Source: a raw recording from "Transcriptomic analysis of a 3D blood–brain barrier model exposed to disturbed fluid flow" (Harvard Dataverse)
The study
The authors build a bifurcating channel in a collagen-based hydrogel, line it with human brain endothelial cells (hCMEC/D3), surround it with smooth muscle cells and astrocytes, and expose it to flow for 24 h. They study gene expression and barrier function under different flow patterns, including the role of lumican, a matrix proteoglycan.

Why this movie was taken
It is one of a set of permeability recordings, one per stage position. Condition, inferred from the file name: endothelial lumican siRNA with lumican added to the gel (dose not in the file name). After flow, the live vessel is perfused with 4 kDa FITC-dextran at 10 µL/min. Grey is widefield dextran fluorescence, with no optical sectioning; cells are unlabelled. Lumen diameter is about 944 µm in the paper. There are 21 frames, 30 s apart, 0 to 600 s; 4.88 µm per pixel, field 3.3 mm. Contrast is fixed, gamma 0.8; brightness cannot be compared between movies. Frames are not registered, so whole-field shifts are probably stage or device movement. Unknown: dye start time, flow direction, which vessel, and whether the region had disturbed or fully developed flow.

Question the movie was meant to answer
How does dextran fluorescence inside and outside the lumen behave over 10 min of perfusion?

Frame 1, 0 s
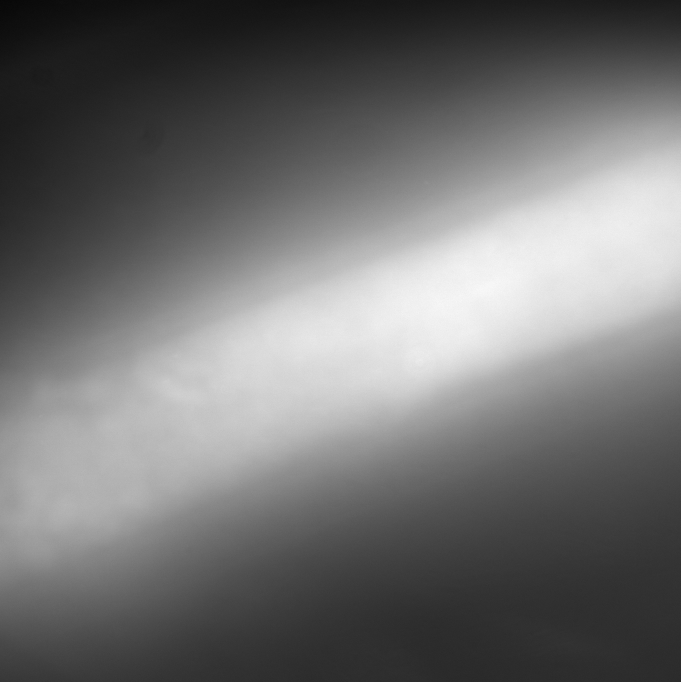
This is an engineered brain vessel: hCMEC/D3 endothelial cells line a channel in collagen gel, with smooth muscle cells and astrocytes around it. In a working blood-brain barrier, tight junctions seal the gaps between endothelial cells and transport through the cells is low, so small hydrophilic solutes cross slowly. The 4 kDa dextran tests that seal, because it should cross mainly between cells and then diffuse through the collagen. Here, by the file name, the endothelium has lumican knocked down while the gel contains added lumican, so the recording asks how well the lining holds back tracer when lumican comes from the matrix rather than from the endothelial cells.

The lumen already carries dextran at 0 s, appearing as a continuous bright band, so this is not a dye-free baseline. Signal falls toward one end of the vessel, which could mean incomplete filling, but uneven illumination or a change in vessel depth would look similar. Fluorescence also fades gradually into the gel, farther on one flank than the other. Some dextran may already have crossed, but without sectioning, out-of-focus lumen light gives a similar halo. Only the change in gel signal relative to the lumen over time can begin to separate them.

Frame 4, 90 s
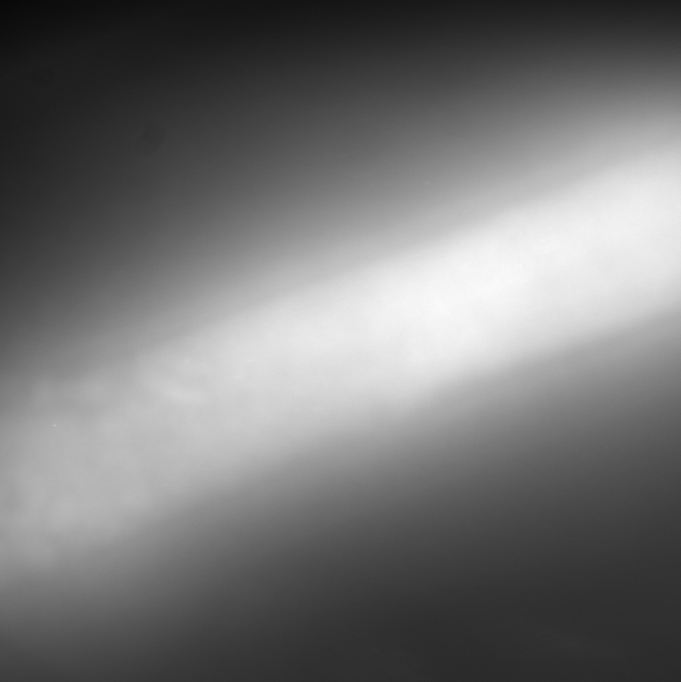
Dextran is already crossing the endothelium. Over 90 s the lumen signal rises about 2%, while the gel 100–300 µm outside both walls rises 6–8%. The gel's absolute gain is also nearly twice the lumen's. Glare from a brighter lumen should add less signal to the gel than the lumen itself gains, so most of this rise is probably new tracer in the collagen. Small bright specks turn up at different places along the lumen in successive frames, probably particles carried by the perfusate, though 30 s spacing hides their direction.

If the full 10 µL/min passes through this vessel, the visible lumen volume should be replaced in roughly 15 s. The lengthwise fade nevertheless persists, so the incomplete filling suggested at 0 s is now less likely than a depth or illumination difference.

A 4 kDa dextran should diffuse only about 100–150 µm through collagen in 90 s. The millimetre-wide halo present at 0 s must therefore be mostly lumen glare or earlier leakage. The gain is spread along both walls with no distinct leak site, which fits many small paracellular paths.

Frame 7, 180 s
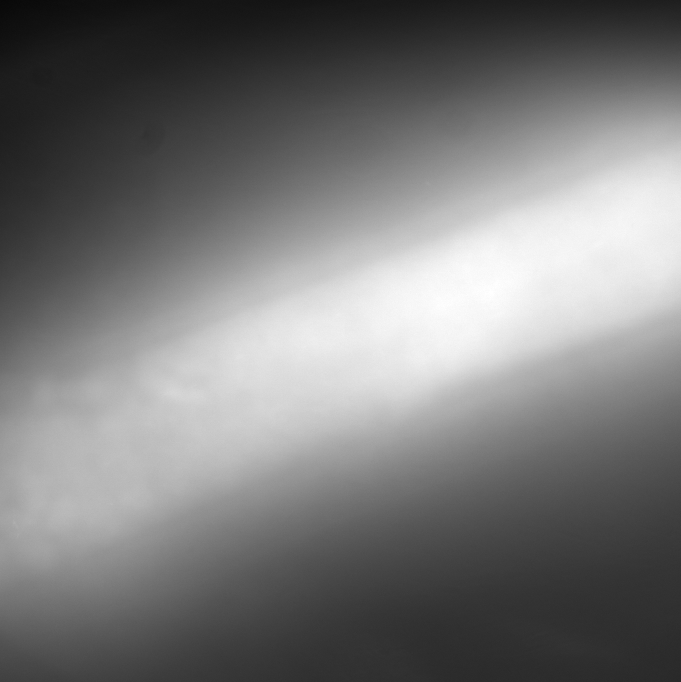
Dextran keeps crossing the endothelium and collecting in the collagen. Between 90 and 180 s the near-wall gel rises another 5–6%, by similar amounts on both flanks, while the lumen rises just under 2%. The gain is largest about 150 µm outside each wall and fades smoothly into the distant gel, which gains little. That shape fits a source along the vessel wall and diffusion away from it. The gain also reaches beyond the roughly 190 µm that diffusion alone would allow since 0 s, because newly leaked dye glows out of focus and dye that leaked earlier is still spreading.

The brightening is smooth along the wall, with no plume, which fits diffuse paracellular passage better than one large tear. One elongated bright body appears in the lumen at 150 s and is gone by 180 s, so flow probably carries it. The mottling and a bright patch in the dimmer stretch stay put, suggesting features attached to the lining.

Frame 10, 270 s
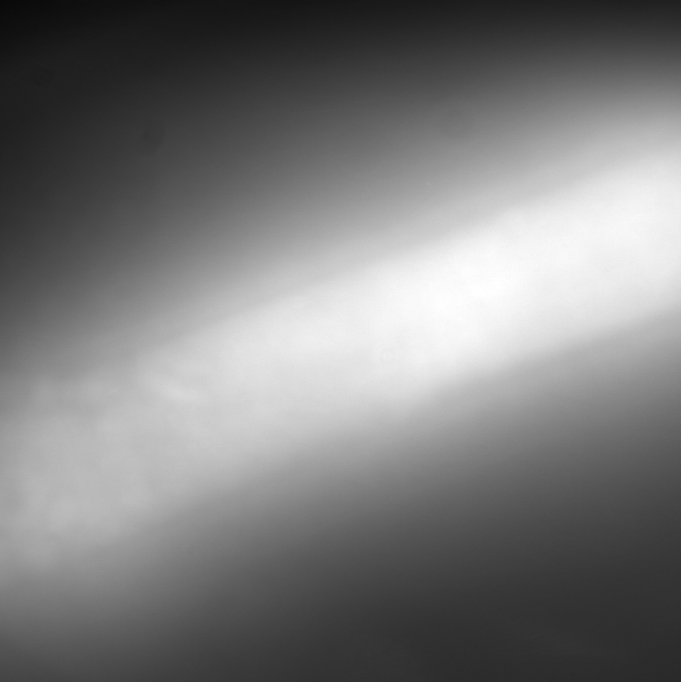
The endothelium goes on leaking at a steady rate. From 180 to 270 s the lumen signal levels off, gaining under 1%, while the near-wall gel on both flanks still gains 4–5%. In absolute terms the gel now gains about three times as much as the lumen, which lumen glare cannot explain. The result holds in the dimmer stretch, where the display is far from white and a lumen rise could not be hidden. No sharp front advances, but none is expected: tracer released all along the wall spreads as a smooth gradient, and widefield light blurs it further.

The lining looks mechanically stable, since neither wall shifts outward and no plume marks a tear. Dextran therefore probably passes through many junctions rather than a single break. The attached bright patch stays near the same site, whereas a small bright body in the dimmer stretch appears only at 240 s. Faint rings also come and go in the lumen, probably perfused particles or shed cells, so flow likely continues.

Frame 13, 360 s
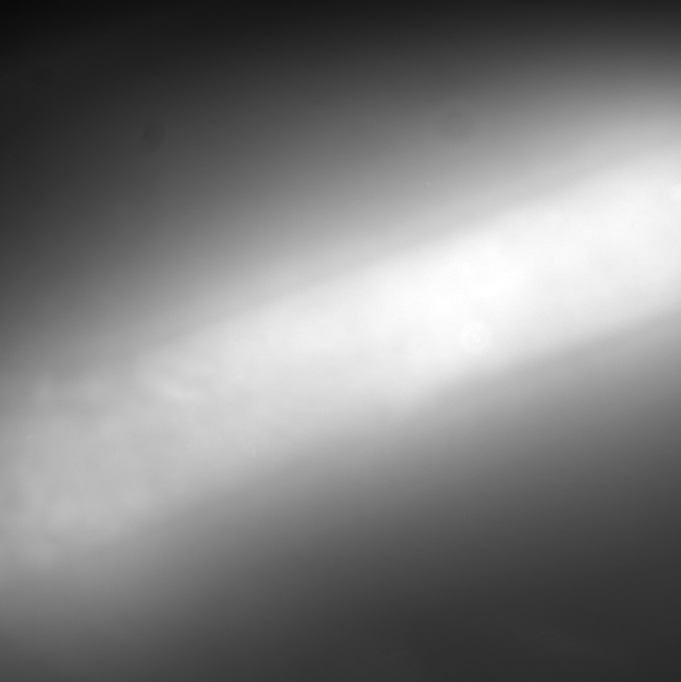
The endothelium leaks at a nearly constant rate, without progressive failure. From 270 to 360 s the gel signal outside the walls keeps growing about as fast as in the previous interval, with 3–4% more near the wall, while the lumen gains under 1%.

The size of the gain gives a rough scale. If permeability were about 10⁻⁶ cm/s, the dextran crossing in 360 s, spread over some 250 µm of collagen, would average only 1–2% of the lumen concentration. The near-wall gain since 0 s is instead about 12–13% of the lumen signal, closer to what 10⁻⁵ cm/s would give. Out-of-focus light makes this an order-of-magnitude figure. It is plausible for these cells: another hCMEC/D3 chip passed 10 kDa dextran at 1.5 × 10⁻⁵ cm/s [PMC6584314], and hCMEC/D3 junctions are loose because they carry little claudin-5 [PMC7449095].

A round, dye-poor spot about 150 µm across has been emerging in the gel, nearly half a millimetre from one wall. It is probably a bubble or another body that keeps dextran out. Perfusion probably continues: an elongated body appears in the lumen at 300 s and is gone by 330 s. At the expected mean speed of about 0.24 mm/s, a midstream body would leave before the next frame, so these cannot give flow direction.

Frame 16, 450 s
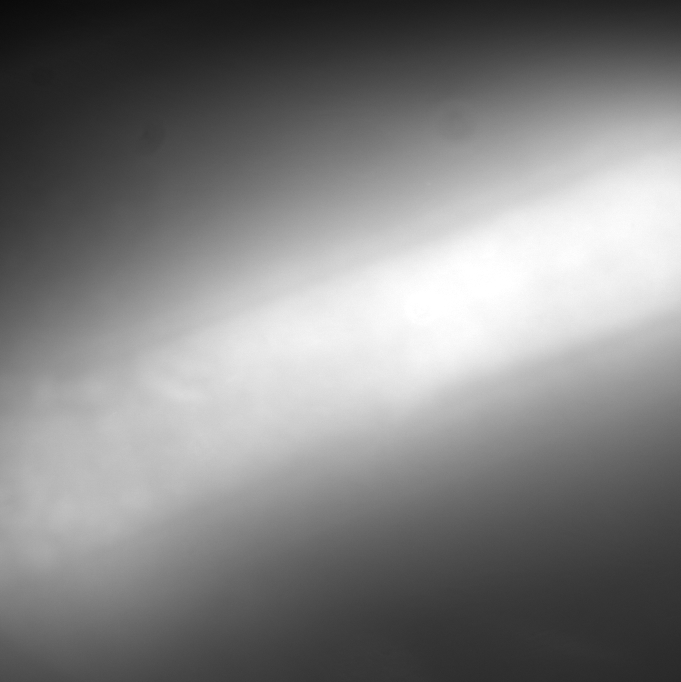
Tracer continues to enter the gel and now visibly spreads away from the vessel. From 360 to 450 s the lumen gains about 1% and the near-wall gel on both flanks gains about 4%. The gel about a millimetre out, still dim, is now gaining faster than it did at the start, while gain beside the wall has slowed. The place of greatest gain on the longer-halo flank has moved from about 160 to 200 µm outside the wall. Dextran that crossed at 0 s could by now have diffused roughly 300 µm, so this slow broadening fits continued leak plus diffusion through collagen. It remains smooth along the wall, with no local plume, which argues against a new breach.

The streak attached to the lining keeps its place and the walls do not shift, so the endothelium shows no visible detachment. A ring in the lumen at 360 s is gone by 390 s, and another at 420 s is gone by 450 s, consistent with carried particles or shed cells. Flow is slower near the wall than in midstream, so bodies there could stay in view longer, but these rings cannot be linked confidently to give direction.

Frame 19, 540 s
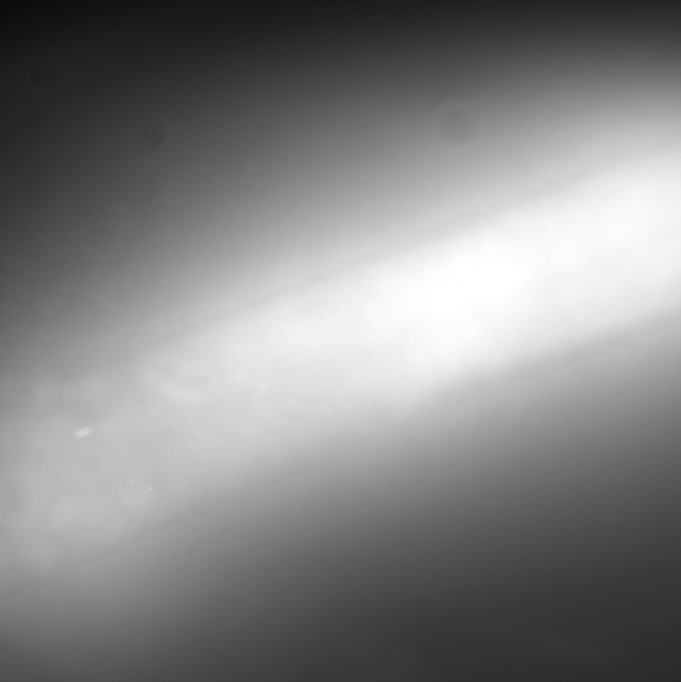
The endothelium still lets dextran through into the collagen, although the near-wall rise is slowing. From 450 to 540 s the lumen is nearly level, gaining about 0.6% even in the dimmer stretch where display saturation cannot hide a rise. The near-wall gel gains nearly 3%, about three times the lumen's absolute gain. A level lumen makes this a cleaner test: its glare should be almost constant, yet the gel lifts on its own. Summed over the gel, signal grows only slightly more slowly than before. Slower gain beside the wall therefore reflects mainly tracer moving outward rather than junctions resealing.

The perfusate still appears to move. Rounded bodies show in the brighter stretch at 510 s and are gone by 540 s, when several sharp specks and a paired, elongated body appear in the dimmer stretch. These are probably debris or shed cells near the focal plane. The elongated body lies roughly along the vessel, so motion during exposure could have stretched it, but its own shape would explain that too. The streak attached to the lining keeps its place and brightness, so nothing suggests detachment.

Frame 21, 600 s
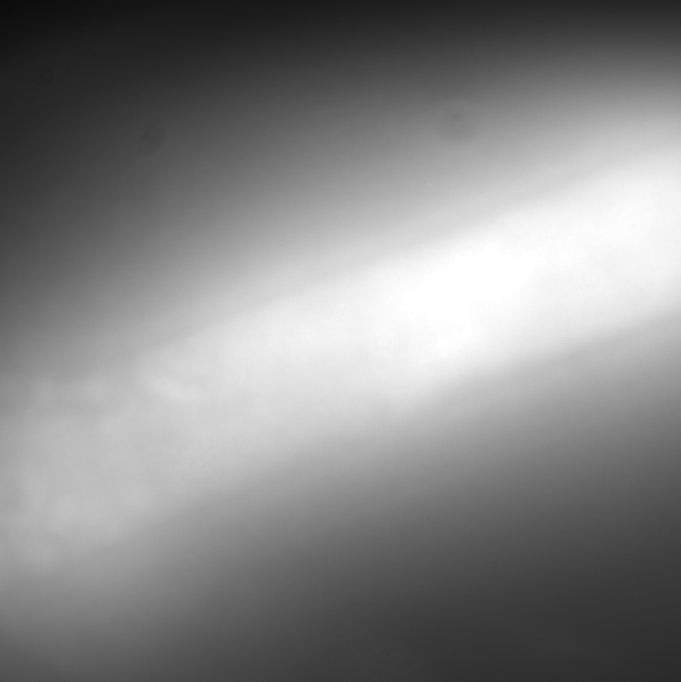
The endothelium ends the recording leaking slowly and evenly, with no sign of sudden failure. From 540 to 600 s the near-wall gel gains nearly 2% while the lumen gains about 0.5%. Over the whole 10 min the lumen signal rises about 8%. The gel 100–300 µm outside the walls rises 30–34%, and the gel 300–500 µm out rises 40–45% from its dimmer start. The gel's absolute gain near the wall is about twice the lumen's, so tracer has entered the collagen on both flanks. Greatest gain now lies about 200–240 µm outside the walls, and the 350 µm that dextran could have diffused since 0 s helps explain the broad, frontless spread. The missing dye-free baseline and out-of-focus light still prevent an exact permeability. This movie alone also cannot show whether added lumican compensates for the knockdown.

The elongated body and sharp specks are gone by 570 s, when only a few faint specks remain. Those are gone by 600 s while faint rings still show elsewhere in the lumen, consistent with continued perfusion. The attached streak stays in the same place. The dye-poor spot in the gel stands out more clearly than before, as surrounding tracer builds up or the body itself grows.

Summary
An hCMEC/D3 endothelium lines this engineered vessel. Its cell-cell junctions should slow the passage of 4 kDa dextran into the collagen, where any leaked tracer then diffuses. Dextran already fills the lumen at 0 s, with a wide halo over the gel, so the first arrival of tracer is not recorded. Over 10 min the lumen signal rises about 8%, mostly in the first 3 min. The gel 100–300 µm outside the walls rises 30–34%, on both flanks, and gains about twice as much signal in absolute terms as the lumen. The same holds in the dimmer stretch, where saturation is not a concern, and lumen glare cannot explain it. Total gel signal climbs almost steadily, by about 5–6% of its starting value every 90 s. Gain beside the wall slows while gain farther out quickens, as expected for tracer that leaks and then diffuses. No plume, tear or wall displacement appears. Bodies come and go in the lumen, so perfusion probably continues.

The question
Fluorescence inside the lumen rises a little and nearly levels off, while fluorescence outside rises steadily and proportionally four times as much. This is best read as slow, diffuse leak across the endothelium, probably through its junctions, without a focal breach or worsening. Frames at 0, 180, 360 and 600 s show it best. The gain corresponds to an apparent permeability of order 10⁻⁵ cm/s. That is only a rough figure, because there is no dye-free baseline and out-of-focus light mixes lumen and gel. Another hCMEC/D3 chip gave 1.5 × 10⁻⁵ cm/s for 10 kDa dextran [PMC6584314], so such leakiness is not unusual for these cells. One movie cannot show whether gel lumican offsets the endothelial knockdown. A recording of knockdown without added lumican also shows the gel gaining more than the lumen, on one flank, but its vessel, magnification and exposure differ.

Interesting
1. The starting halo extends farther on one flank along most of the vessel, but not in the brightest stretch, and both flanks gain almost equal signal over 600 s. The asymmetry therefore probably reflects geometry, illumination or earlier leakage more than a leakier wall. Confidence is moderate. Confocal perfusion from a dye-free start, with junction staining of both walls, would test it.

2. A streak and mottling stay fixed in the dimmer stretch from 0 to 600 s, with steady streak contrast. Fixed position suggests structure on the lining, perhaps uneven endothelium, dextran-binding debris or tracer uptake. In the gel, a round, dye-poor spot about 150 µm across grows clearer throughout, probably a bubble or a body that excludes dextran. Confidence is moderate that the streak is attached, low on either identity. Washing out the dye, imaging in transmitted light, then staining nuclei, VE-cadherin and ZO-1, would separate these.

3. Transient bright bodies and rings cross the lumen (for example, the ring and the bright body at 360 s). An intact cell should exclude dextran and look dark, so bright ones may be dye aggregates or dying cells that took up or bound tracer. Confidence is low. Collecting the outflow for viability and CD31 staining, with filtered-dye and cell-free channel controls, would test whether the knockdown lining sheds cells.

